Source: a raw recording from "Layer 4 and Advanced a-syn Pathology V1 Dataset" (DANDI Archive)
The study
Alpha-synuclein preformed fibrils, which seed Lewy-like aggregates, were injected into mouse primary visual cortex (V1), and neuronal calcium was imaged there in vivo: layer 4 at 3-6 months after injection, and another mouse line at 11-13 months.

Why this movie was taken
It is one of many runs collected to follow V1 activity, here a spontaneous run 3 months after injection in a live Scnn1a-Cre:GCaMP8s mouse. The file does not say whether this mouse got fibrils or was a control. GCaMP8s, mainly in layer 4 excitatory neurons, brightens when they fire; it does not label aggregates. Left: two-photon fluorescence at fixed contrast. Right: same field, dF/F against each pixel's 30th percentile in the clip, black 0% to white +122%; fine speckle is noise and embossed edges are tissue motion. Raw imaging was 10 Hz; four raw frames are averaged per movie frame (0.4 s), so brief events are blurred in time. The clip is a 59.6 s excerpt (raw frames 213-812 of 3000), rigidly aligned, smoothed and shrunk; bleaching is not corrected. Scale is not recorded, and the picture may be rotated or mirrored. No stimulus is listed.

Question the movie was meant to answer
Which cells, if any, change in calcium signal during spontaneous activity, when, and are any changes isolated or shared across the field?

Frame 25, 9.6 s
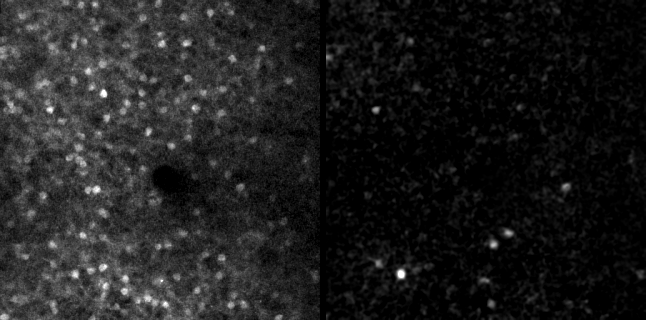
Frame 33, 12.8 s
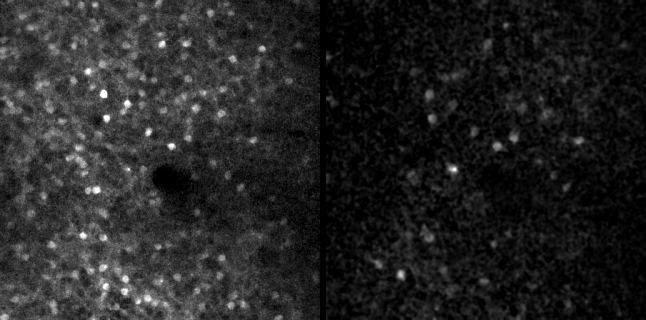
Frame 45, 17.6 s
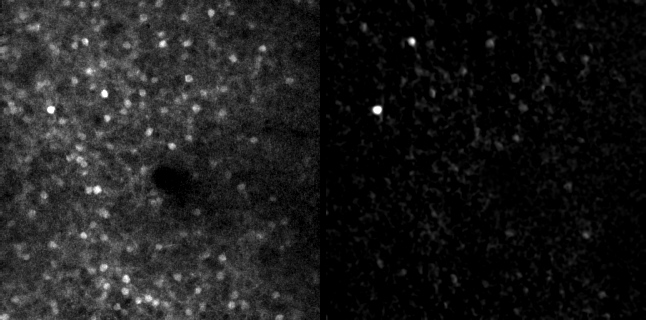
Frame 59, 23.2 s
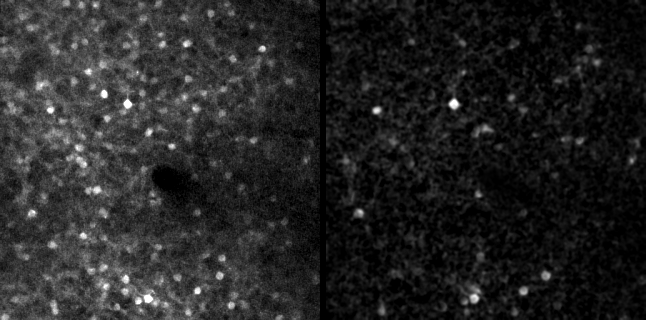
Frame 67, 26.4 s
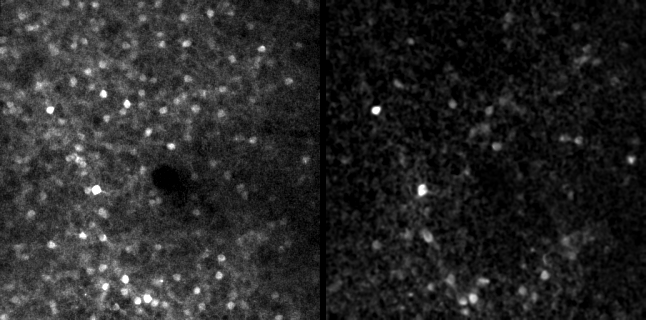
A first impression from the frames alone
The long-active neuron may be strongest when the rest of the field is dim. Seen: this cell is already visible at 6.8 s and strong at 8.4 s, around the first field-wide fall. It is at the display maximum through the second fall (18.4 s) and again at the lows near 25.2 and 32.4-34 s. It is weaker when background is raised (23.2-24.4 s, 31.2 s, 38.4 s). A brighter haze would add to its signal, so contamination or collected light would give the opposite relation. Inference: the cell may be released, or driven, in a state where shared input falls. The match is imperfect: it stays strong at 27.2-28.0 and 35-37 s and is silent at the 46 s low. With so few cycles, chance is a serious alternative.

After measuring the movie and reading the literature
Long-firing neuron seems brightest when field dims
One mouse visual-cortex neuron stayed active for about 23 seconds and, while on, was often brighter when its surroundings were dimmer, but over the whole minute the link is no stronger than chance would give.

The test that would settle this, the full run with behaviour records, could not be done; on the excerpt available, the whole-clip link came out null.

During one minute of spontaneous activity, one neuron in mouse visual cortex rises at about 6.8 s, fades by 14.8 s, then stays bright from about 16 to 38 s. Its longest run above 50% dF/F is 23.2 s, against 8.0 s for the next of 129 somata. The first reader saw it brighter when the surrounding field was dim.

The frame-by-frame account holds. The display had clipped most of the soma, so I estimated amplitude from unclipped pixels: 313 and 328 at the lows near 18.4 and 33.2 s, 232 and 195 at brighter moments near 23.6 and 38.4 s. Clipping had hidden part of the relation. Frame averaging cannot create it over seconds; a short excerpt with about four lows can, by chance.

The rule fails over the whole clip. The cell was silent at the deepest low (5.6 s) and at 46.8 s, and the whole-clip correlation of -0.15 to -0.20 is inside the shuffled range. In the reader's window it is -0.54 to -0.63, but allowing for window choice gives p of 0.05 to 0.08.

One result goes against the chance reading. In a window set by rule, the cell's own active period, the correlation is -0.64 and no shift reached it. Applying the same test elsewhere, 2 of 9 cells active for 10 s or more in the mouse's other spontaneous movie had p<0.05, against 0 of 5 in its gratings movie. Over all 25 long-active cells tested, 3 passed where about 1.25 are expected. The other 6 long cells in this movie were all positive. An earlier test on clipped traces had found none in the other movies.

I still favour a sustained, weakly coupled neuron whose slow cycles happened to oppose the field (about 55%). True opposite modulation while on is a serious alternative (about 35%). What is seen is a long active run and an inverse trend within it, in one cell. Being 'released' by falling input is untested, and the injection is unstated.

Even if real, the kind is known: in visual cortex, including Scnn1a layer 4 mice, about a fifth of neurons are depressed around fidgets while others rise (PMC9512619), and V1 neurons range widely in population coupling (PMC13171287). What would be new is grading within one cell's long active period. No source paper was found.

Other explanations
1. Genuine opposite modulation while active (a state-dependent cell favoured when shared input falls). About 35%. For: on-window -0.64, robust to leaving out dips, 2 of 9 long-active cells in the other spontaneous movie against 0 of 5 in the gratings movie. A second cell (x=85, y=41) has -0.57 in its own window, though of 34 such windows only 5 are below -0.3 and 15 are above +0.3. Against: silent at two lows, whole-clip null, the other 6 long cells of this movie all have positive on-window r (0.22 to 0.45), no behaviour record.

2. Contamination or neuropil over-subtraction creating the inverse. About 4%. Against: the raw soma trace gives nearly the same value in frames 18-102 (-0.50, p=0.040), and haze would push the correlation positive. For: in frames 41-97 the raw trace is weaker (-0.41 detrended, p=0.12).

3. Motion, focus or light fluctuation. About 4%. The uniform dip is what a light change would also give, and the vessel cannot test it. Against: soma excess over neuropil falls less (0.92, 0.93) than background, shift and template match do not follow the field, and a light change would dim the target too.

4. Processing. About 2%. Four-frame averaging (0.4 s), resizing and alignment cannot make an inverse relation lasting several seconds. Display clipping flattens the plateau and had hidden, not created, it. Excerpting 60 s of 300 s can produce it by chance: only about four deep lows are in the clip. This is part of the best explanation.

5. A fibril effect: not testable, because the injection is not stated and aggregates are not labelled.

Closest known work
NEAREST, PMC9512619 (passages opened): two-photon imaging of mouse visual cortex including Scnn1a layer 4 cells; around spontaneous fidgets 12% of cells are active, 13.9% phasic, 21.3% depressed, 52.8% neutral. Same: opposite state responses among excitatory visual cortex cells. Differs: aligned to behaviour, no fibril injection, clusters over many cells. Left as new, if real: an inverse relation graded within one cell's long active period; the passages read do not address this.

PMC13171287 (passages opened): soloists and choristers in macaque V1/V4; individual cells change coupling with condition. Same: a range of population coupling. Differs: macaque electrophysiology, attention task.

PMC8643497 (passages opened): fibril-seeded mice, somatosensory layer 2/3, raised activity, and raised pairwise correlation during whisking. Same: fibril model, calcium imaging. Differs: area, layer, striatal seeding, no anticorrelated cells in the passages read.

PMC5883328 (abstract only): arousal effects depend on modality; population signal. PMC6450901 (abstract only): strong body coupling with weak neuron coupling, rat motor cortex. PMC6525101 and PMC4449271 could not be opened.

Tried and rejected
- Raw, detrended and differenced correlations, lags of +/-8 s, circular shifts, ranks over 129 somata; the run stopped on a software argument and was completed in a check.
- Unclipped rim pixels: same sign, weaker; whole clip -0.04, frames 41-97 -0.30, p=0.15.
- Unclipped Gaussian amplitude.
- Window search with two nulls, leave-one-dip-out.
- Long-active cells elsewhere on clipped traces: none significant; superseded by the unclipped, rule-defined window test in all six movies, which found 2 in the other spontaneous movie.
- Vessel intensity as a light monitor: unusable, at display floor.
- Registering mouse 1389's other fields: peak correlation 0.088, no better than the unrelated-mouse control at 0.090.
- Frame shift and template match as causes of the dips.
- Not runnable: full 3000 frames, pupil, running.

